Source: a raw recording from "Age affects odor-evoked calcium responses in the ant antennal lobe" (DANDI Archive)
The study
The authors image odour responses in the antennal lobe of living clonal raider ants (Ooceraea biroi), asking whether odour coding differs between young, nurse-like ants (about two weeks) and older, forager-like ants (about two months). Ants receive general odorants, alarm pheromones or paraffin oil solvent.

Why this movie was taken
It is one of many recordings in the collection, not chosen for what it shows. A 60-day-old clonal line B worker receives 48% ethanol, a general odorant, triggered from 2.4 to 7.4 s. GCaMP6s in Orco-positive olfactory sensory neurons reports calcium in their axons in the glomeruli. Two-photon, right antennal lobe; up is lateral, right is anterior, though the picture may be rotated or mirrored. Top row: mean of 4 planes 25-70 µm deep; bottom row: mean of 4 planes 85-130 µm deep. Left: fluorescence. Right: change from the first 3 volumes (dark grey none, brighter a rise, black a fall). 40 volumes, 1.21 s apart, 0 to 47.18 s; 0.385 µm pixels. Only 8 of 33 planes are used, so other glomeruli are missed. Planes are aligned in x and y only; depth shifts can cause flicker or mottling, and bleaching slow dimming.

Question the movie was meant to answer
Does calcium in the sensory axons change around the ethanol stimulus in this older ant, and if so where and when?

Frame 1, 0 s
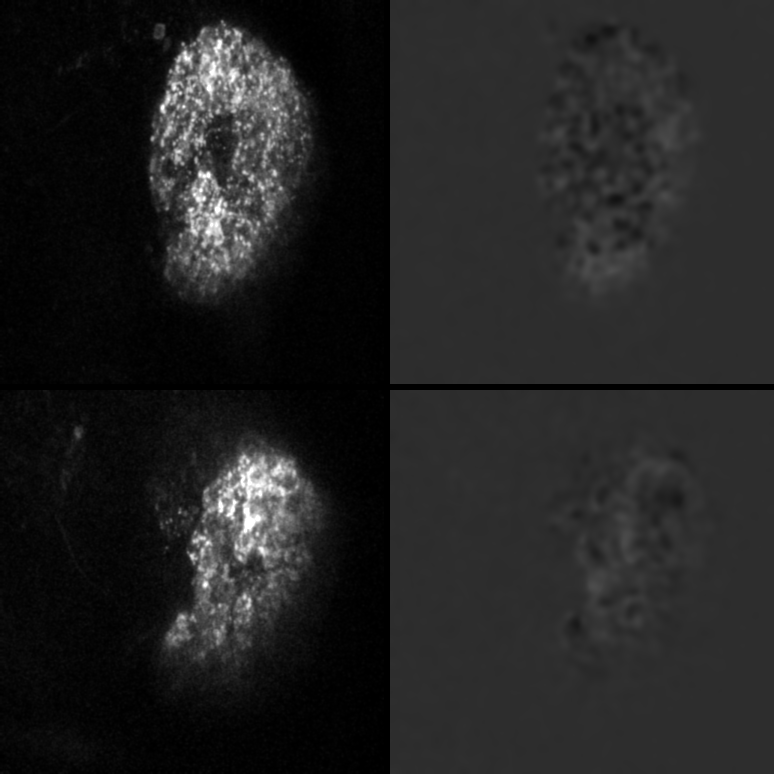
The olfactory sensory neurons whose axons fill this antennal lobe are at rest, before any ethanol arrives. Their cell bodies and dendrites sit in sensilla on the antenna; each axon runs to the lobe and ends in a glomerulus. In insects generally, neurons sharing a receptor converge on the same glomerulus, where they drive projection neurons and local interneurons. Ants have a greatly expanded receptor family and correspondingly hundreds of glomeruli. When odorant opens receptor-Orco cation channels, spikes travel to the terminals and calcium enters through voltage-gated channels, so GCaMP6s here reports presynaptic input, with a decay slow enough to catch at 1.2 s per volume.

The terminals already glow at rest, densely speckled through the shallow neuropil and in rounder, glomerulus-like clumps at depth, which reflects indicator level and resting calcium together. The dark core in the shallow planes probably lacks labelled terminals, perhaps holding tracts or other neurites. This volume belongs to its own baseline, and the fine mix of small rises and falls across both depths fits slight tissue movement better than glomerular activity. The test is whether ethanol, a general odorant, raises calcium in particular glomeruli of this forager-aged ant.

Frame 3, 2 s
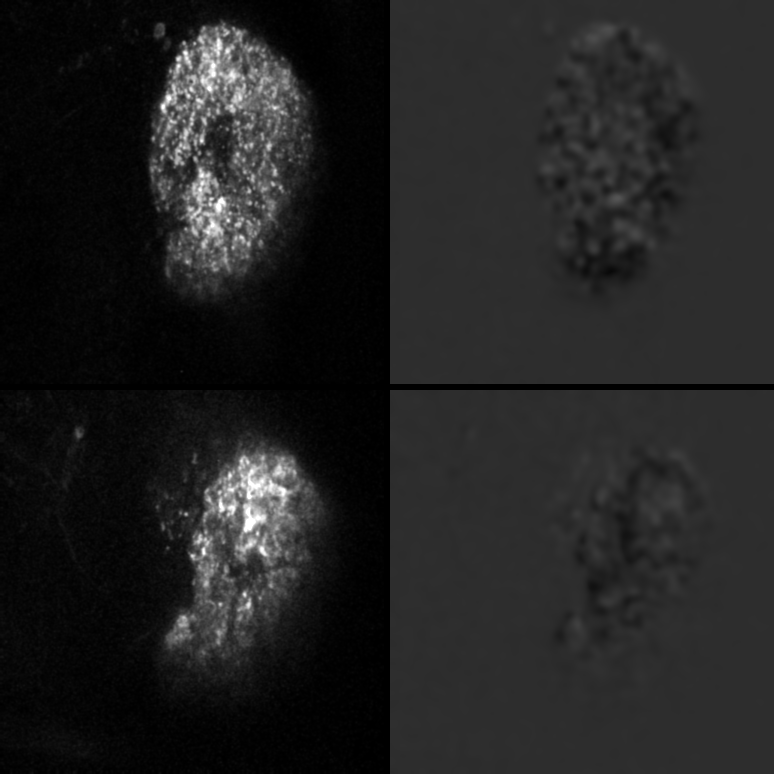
The sensory axons still show no recognisable odour response. This volume falls right at the ethanol trigger, so vapour has probably had little or no time to reach the antenna, cross the sensillum fluid and open receptor-Orco channels.

Fluorescence instead drifts across the whole lobe. The medial end of the shallow neuropil, about a tenth brighter than baseline at 0 s, is now about a tenth dimmer, part of the anterior margin dims with it, and the lateral tip goes the other way and brightens. Fine rises and falls mix in the interior. At depth, a rounded lateral region had a bright rim and dark centre, and now has a dark rim and faintly brighter centre. The reversal is partly built in, because these three volumes define the baseline and the middle one lies near their mean. Still, gain at one end of the lobe with loss at the other fits tissue tilting or sliding slightly in depth, perhaps from muscle or haemolymph movement, better than neurons being silenced. Any ethanol response must therefore stand out from this drift, staying confined to particular glomeruli.

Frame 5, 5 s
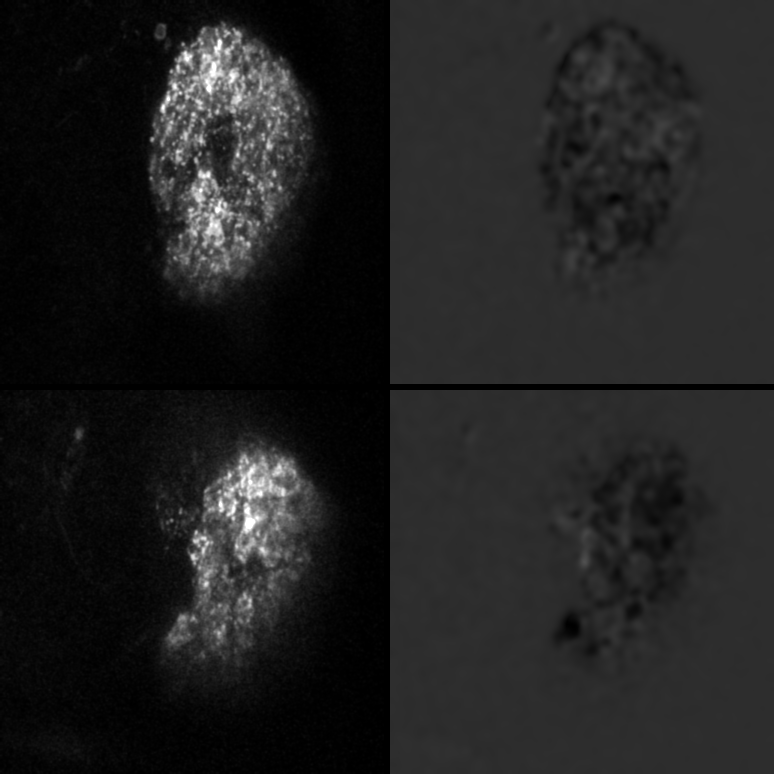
One small patch of sensory terminals begins to brighten while the lobe around it dims, about 2.4 s after the ethanol trigger. It lies in the shallow neuropil lateral to the dark core, is roughly 7 µm across at its brightest, and steps from about 3% below its starting level to about 6% above it. The surrounding speckle now closely matches its 0-1 s pattern, so re-slicing explains the patch poorly. A weak ethanol response, with calcium entering the terminals of one neuron class, is more likely. In another ethanol recording from this ant, the same place brightens at the same time and more strongly. One faint volume is not proof.

Elsewhere signal falls. The deep neuropil has lost 2-4% per volume since 0 s, before the valve opened, so ethanol did not start that decline. A compact clump of deep terminals at the medial-posterior tip now dims by about a quarter in one step, and faint rises appear along the deep posterior edge. In the shallow planes the rim dims and the medial end partly recovers.

A real fall in the clump is possible, through receptor inhibition or GABA acting on the terminals, as known in Drosophila (PMC4994068). Local movement at this tapering tip is also possible: the small labelled body beside the lobe looks hollow again, as at 0 s, so the planes have shifted since the trigger.

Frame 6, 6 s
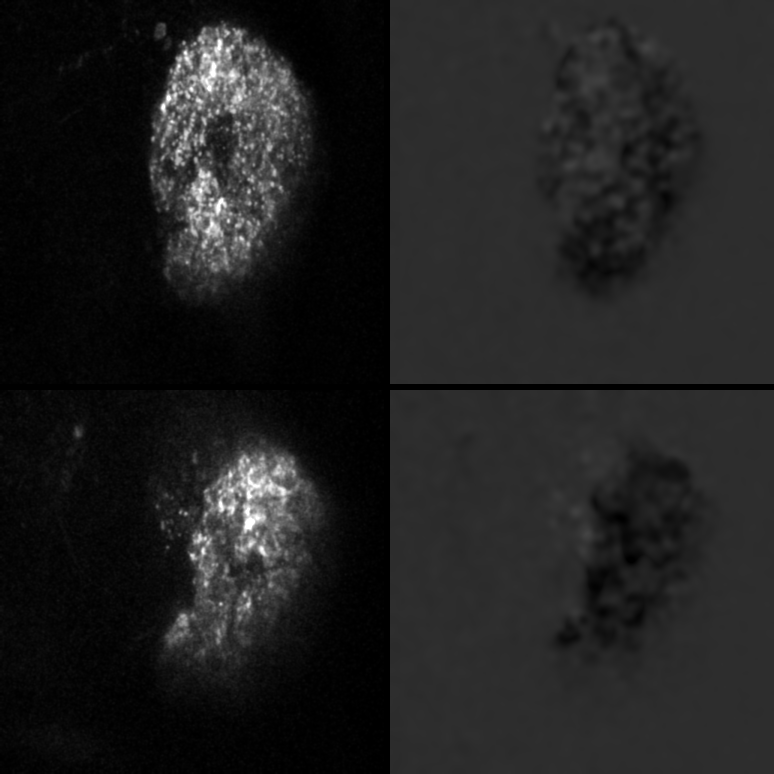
The small patch of terminals lateral to the dark core stays brighter, about 3.6 s after the trigger, while signal falls through most of the lobe. It holds about 6% above its starting level, with a peak about 14% brighter than at 4 s, although the shallow lobe as a whole is about 3% dimmer. The speckle around it is almost the same as at 4 s, so the planes probably cut the same terminals, and a weak ethanol-evoked calcium rise in one glomerulus becomes more credible.

The shallow medial end, nearly recovered at 5 s, swings about a fifth below baseline along with the anterior margin, and nearly all the deep neuropil dims. The deep medial-posterior clump eases while its surroundings darken, the opposite of what sustained inhibition of one glomerulus predicts, so that idea weakens.

The deep loss continues a steady decline that began before the odour, which points to slow drift in depth with some bleaching. Faster shifts ride on it: the labelled body beside the lobe looks less hollow, and sparse axon puncta posterior to the deep neuropil brighten faintly. Ethanol could still add to the loss, by suppressing resting firing or recruiting GABAergic interneurons, but it cannot have started it.

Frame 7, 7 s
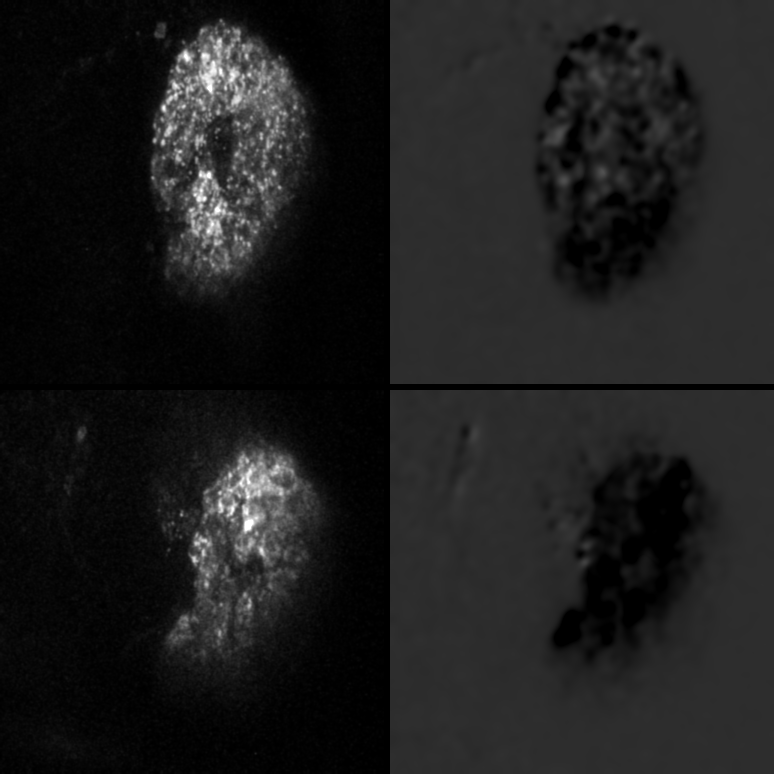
The lobe jolts as the odour period ends, yet the small glomerulus-like patch lateral to the dark core stays about 6% above its starting level while the shallow lobe around it drops to 13% below. Its terminals now glow more evenly within a clear outline, as expected if calcium has risen through one glomerulus. Ethanol excitation there is the likeliest reading, though the jolt means its size cannot be trusted. A second spot on the posterior margin also brightens, but it appears only with the jolt, so it may be re-sliced tissue.

This is the largest one-volume loss so far: the deep neuropil falls to about 24% below baseline, most strongly toward the medial end and along the anterior side, and less so posterior-laterally. The medial-posterior clump, which had eased at 6 s, darkens again. In the shallow planes the margin and medial end dim.

Movement is directly visible: a thin labelled process outside the deep neuropil slides by about 1 µm, leaving a loss beside a parallel gain. A calcium change need not displace anything. Sideways sliding alone should pair losses with gains, and here losses dominate, so the lobe probably also shifted or tilted in depth. Broad presynaptic inhibition or reduced resting firing could contribute; recovery after odour offset would be informative, though returning tissue could mimic it.

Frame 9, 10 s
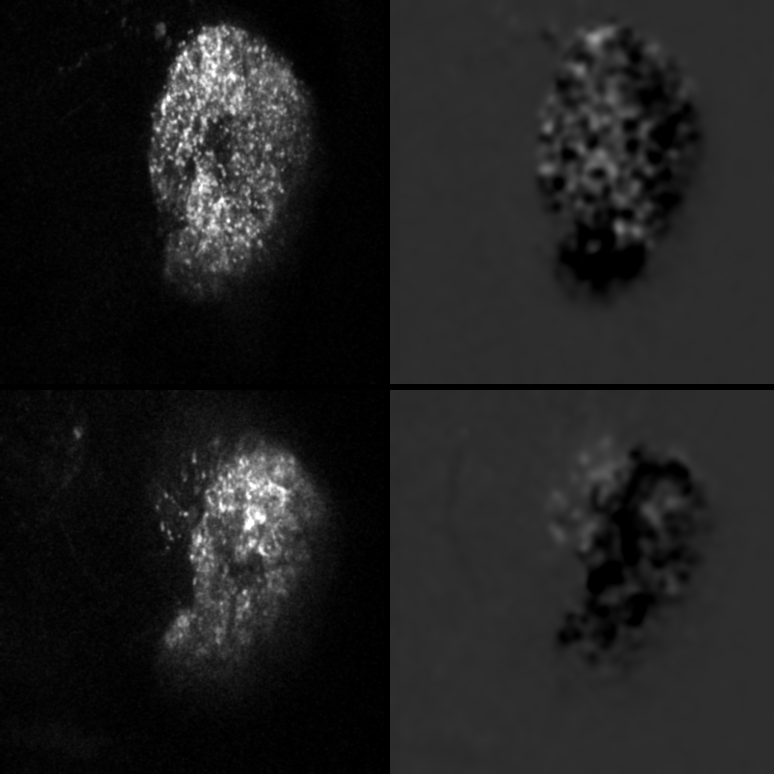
The lobe shifts abruptly after odour offset, just after its glomerulus-like patch stands out most clearly. At 8 s the patch lateral to the dark core is about 12 µm across, evenly filled and about 8% above its starting level, while the shallow lobe around it is about 16% below. GCaMP6s decays over seconds, so a signal outlasting the odour by about 1 s fits an ethanol response. At 10 s the shallow neuropil breaks into fine, interleaved rises and falls, the patch no longer stands out from them, and its calcium cannot be followed.

The broad loss persists at 8 s, with the medial end one solid dark patch, then about half of the shallow loss reverses in the single volume of the shift. At depth, axon puncta posterior and lateral to the neuropil sharpen and multiply, and parts of the anterior-lateral neuropil recover while a curved band stays dim. Structures appearing outside the glomeruli indicate that the planes now cut different tissue, so the posterior-lateral brightening is probably not an odour response.

The shallow medial loss outlasts the odour period, while the deep medial-posterior clump recovers most but not all of its signal. Recovery from inhibition could do this, but tissue moving through the planes at the lobe's tapering ends explains it at least as well.

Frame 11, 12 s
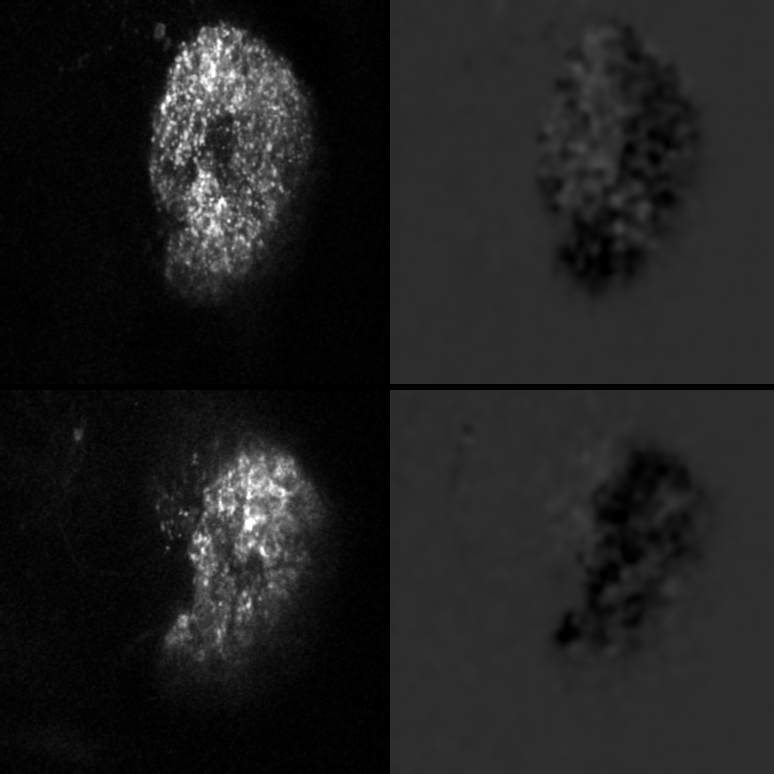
The lobe springs most of the way back towards its earlier position, and the glomerulus-like patch lateral to the dark core reappears, still about 8% above its starting level almost 5 s after ethanol ends. The shallow speckle now closely matches the trigger volume while the lobe as a whole is about 7% dimmer, so the patch is hard to explain by re-slicing alone. Odour-evoked calcium can outlast the stimulus in Drosophila sensory axons (PMC5960692), so a weak, slowly decaying response is plausible.

The displaced pattern holds at 11 s, then relaxes within one volume. The shallow speckle of rises and falls flattens and the solid medial loss weakens, while at depth the axon puncta posterior to the neuropil fade and the curved dim band softens. Such coordinated change inside and outside the glomeruli points to tissue returning to the planes, so much of the medial loss at 10 s was probably movement.

The return is incomplete. The anterior shallow neuropil and most of the deep neuropil stay below baseline, with the anterior-lateral deep part now more evenly dim. The deep medial-posterior clump remains dark while tissue beside it eases, which keeps local inhibition possible, but a residual depth offset at this tapering tip, plus some bleaching, could produce the same loss.

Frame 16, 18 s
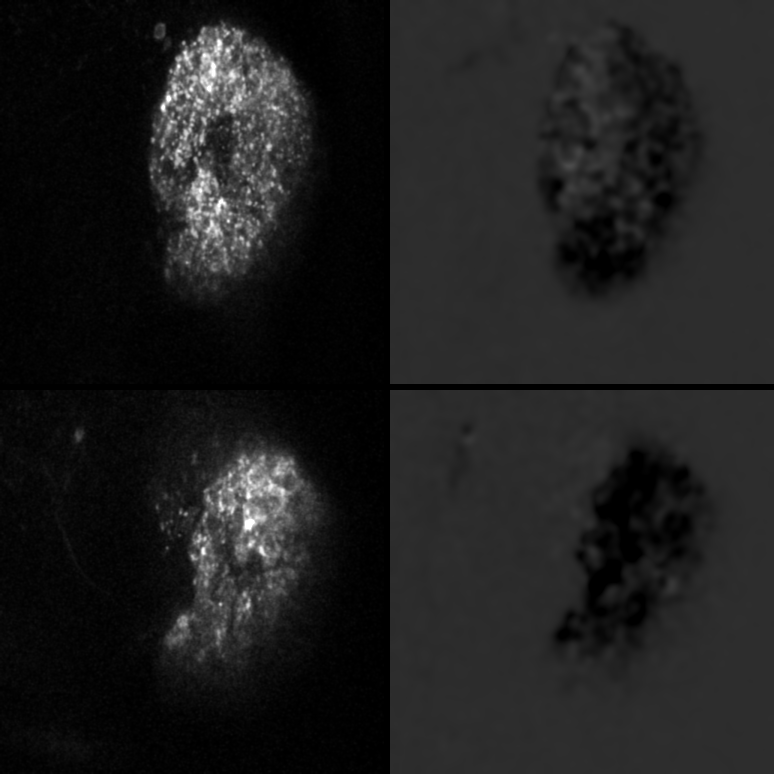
The lateral glomerulus-like patch stays raised at 13-17 s and then slowly weakens, while no new glomerulus lights up and the lobe fails to settle. The patch holds about 4-9% above its starting level and is near the bottom of that range at 18 s, with the shallow lobe around 10% below baseline. A slow fall of this kind fits calcium and GCaMP6s decaying after a weak ethanol response.

The return at 12 s was only temporary. Fine rises and falls build again through the shallow neuropil at 13-15 s, then flatten by 17 s, while the medial end darkens again and stays dark. Such interleaved, reversible changes fit terminals shifting through the planes better than whole glomeruli changing activity.

At depth, the loss becomes deeper and more continuous from 16 to 18 s, about 10 s after ethanol ends. Calcium recovering from brief odour-evoked inhibition should move the other way, although prolonged suppression cannot be excluded. Structures outside the glomeruli change too: a thin, curved process posterior to the deep neuropil becomes clearer, and the labelled body beside the shallow lobe looks hollow again. Continuing depth drift, probably with some bleaching, explains this best. The medial-posterior clump remains dim but no longer stands apart from its surroundings, weakening the case for glomerulus-specific inhibition.

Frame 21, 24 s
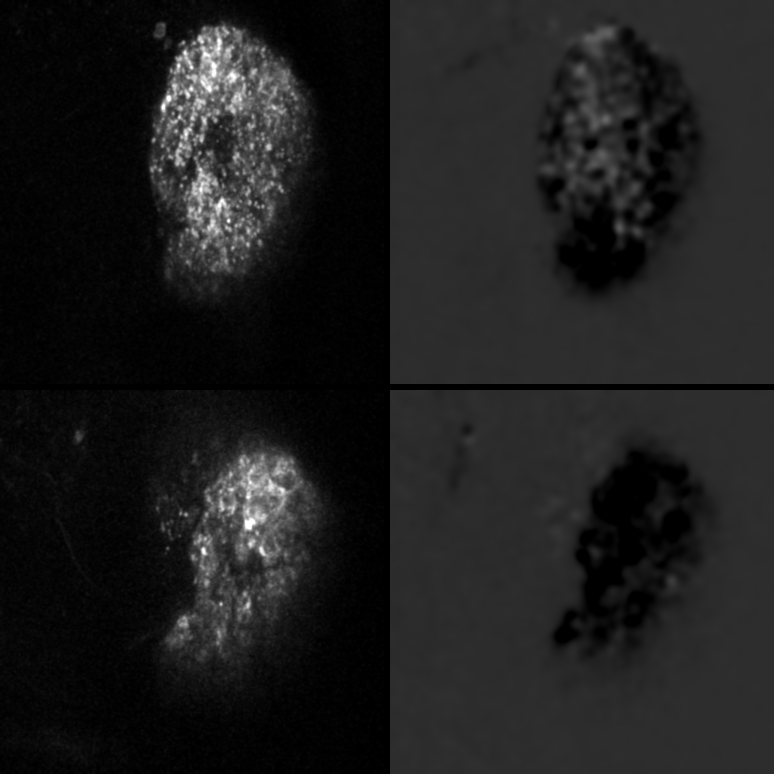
The lobe shifts abruptly again between 19 and 21 s, more than 13 s after ethanol ends, and the lateral glomerulus-like patch has returned to about its starting level. Part of that last fall may be the displacement, but it continues the slow weakening already under way. No delayed calcium rise appears in another glomerulus. The shallow speckle breaks into interleaved rises and falls while the medial end becomes one solid loss. Axon puncta posterior to the deep neuropil brighten from 21 to 23 s, then ease.

This closely resembles the displacement around 10 s, but now comes without odour and lasts through at least 24 s. Its recurrence strengthens the case that the earlier medial loss was mostly movement, perhaps from muscle contraction or haemolymph pressure.

At depth, loss deepens anterior-laterally by 24 s, where ring-like outlines, probably terminals around glomerular borders, look clear. Re-slicing of those glomeruli fits this better than silencing, with some bleaching likely. Prolonged suppression of resting calcium cannot be excluded, but it would not explain the changing puncta outside the neuropil.

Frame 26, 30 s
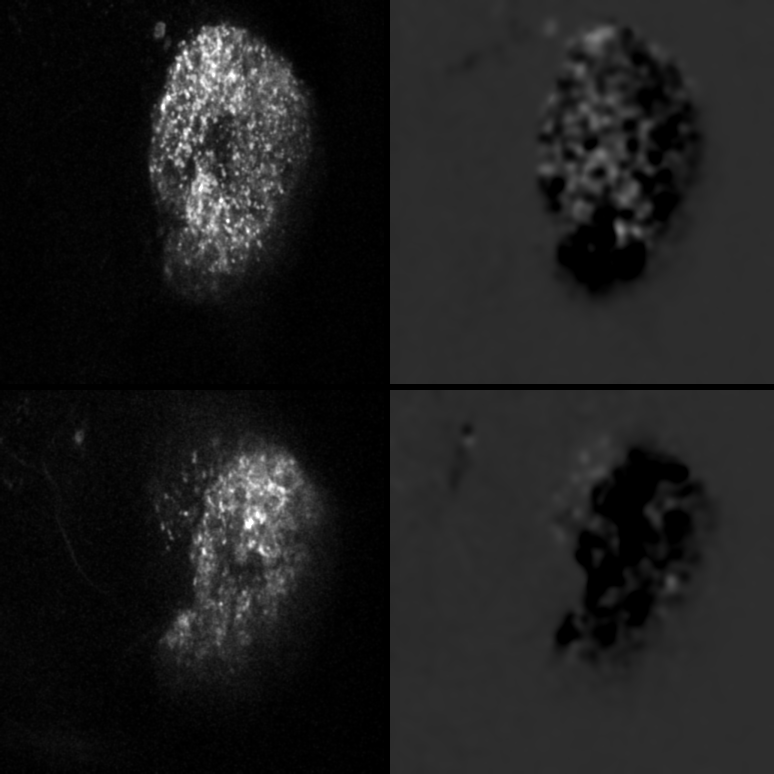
The lobe jolts again at 30 s, more than 22 s after ethanol ends, and its sensory axons show no new glomerulus-filling calcium rise; the lateral patch stays within about 5% of its starting level. The shallow speckle sharpens briefly at 25 s, flattens through 27-29 s, then breaks within one volume into strong, interleaved rises and falls. At the same moment axon puncta posterior and lateral to the deep neuropil brighten and spread, while the ring-like glomerular outlines stay about as crisp as at 24 s but are cut slightly differently. Intact outlines with new puncta outside them support re-slicing of the glomeruli rather than terminals changing activity. Similar displacements around 10 and 21 s suggest recurrent body movement, perhaps muscle contraction or haemolymph pumping, unrelated to the odour.

The shallow medial end and most of the deep neuropil stay below baseline even in the calmer volumes. That fits a lasting depth offset plus some bleaching. Prolonged suppression of resting calcium remains possible, but nothing here ties it to ethanol.

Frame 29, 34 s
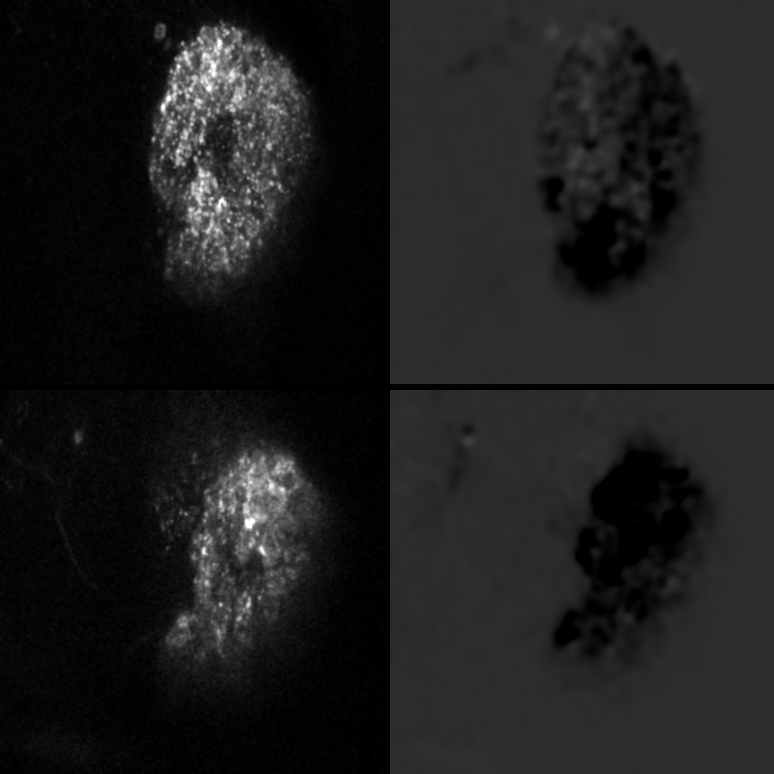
The lobe rocks between two positions, and its sensory axons show no new glomerulus-filling calcium rise, about 26 s after ethanol ends. The displacement at 30 s relaxes at 31 s, returns at 33 s and relaxes again by 34 s. The 33 s pattern repeats the 30 s mosaic almost spot for spot, including a small paired rise beside the medial end, and axon puncta outside the deep neuropil brighten with it both times. Independent terminals would be unlikely to repeat so exact a pattern, whereas fixed anatomy cut twice at the same depth would. Muscle contraction or haemolymph pumping is a plausible driver; at 1.2 s per volume, its true rhythm may be faster.

The shallow medial end stays dim in both positions, so rocking alone does not explain it; slower drift and bleaching probably contribute. By 34 s the medial half of the deep neuropil eases, leaving the medial-posterior clump distinctly dim again, but this late change gives little support for ethanol-evoked inhibition.

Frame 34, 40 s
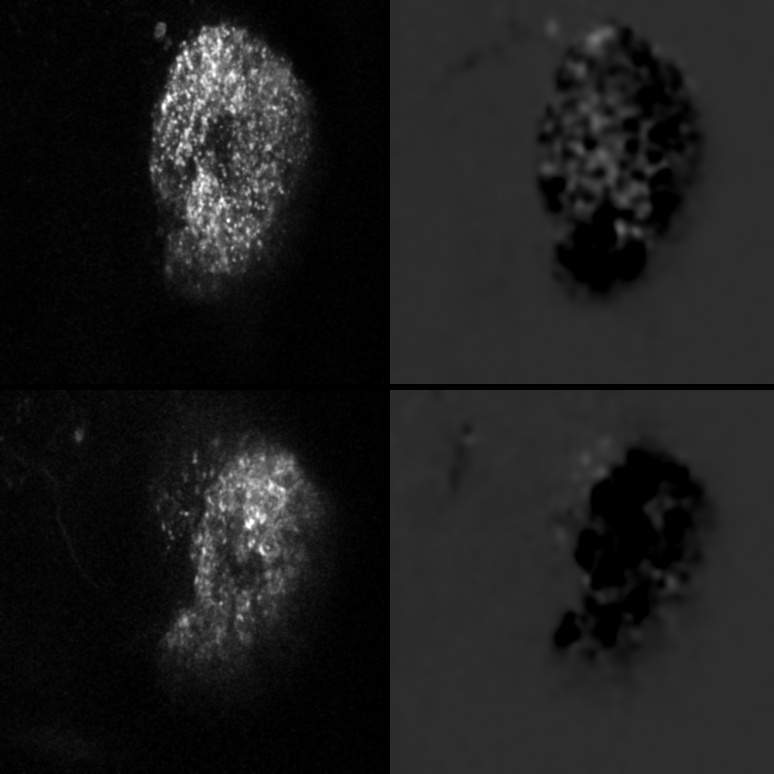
The lobe keeps rocking between the same two positions but now spends longer in the displaced one, and its sensory axons show no new glomerulus-filling calcium rise more than 30 s after ethanol ends. The shallow mosaic returns at 35 s, holds through 38 s, relaxes at 39 s and reappears at 40 s, each time with the same small rise beside the dark medial end. Axon puncta posterior to the deep neuropil brighten with the displaced position. Such repetition again fits fixed terminals being re-sliced, probably by muscle contraction or haemolymph pumping.

The deep medial tissue that eased at 34 s dims again, so the medial-posterior clump stands apart less, and its brief distinctness probably reflected depth. The deep anterior-lateral loss stays nearly solid even at 39 s, when the shallow lobe relaxes, so slow drift, tilt or bleaching probably adds to the rocking. Prolonged suppression cannot be excluded, but nothing ties it to ethanol.

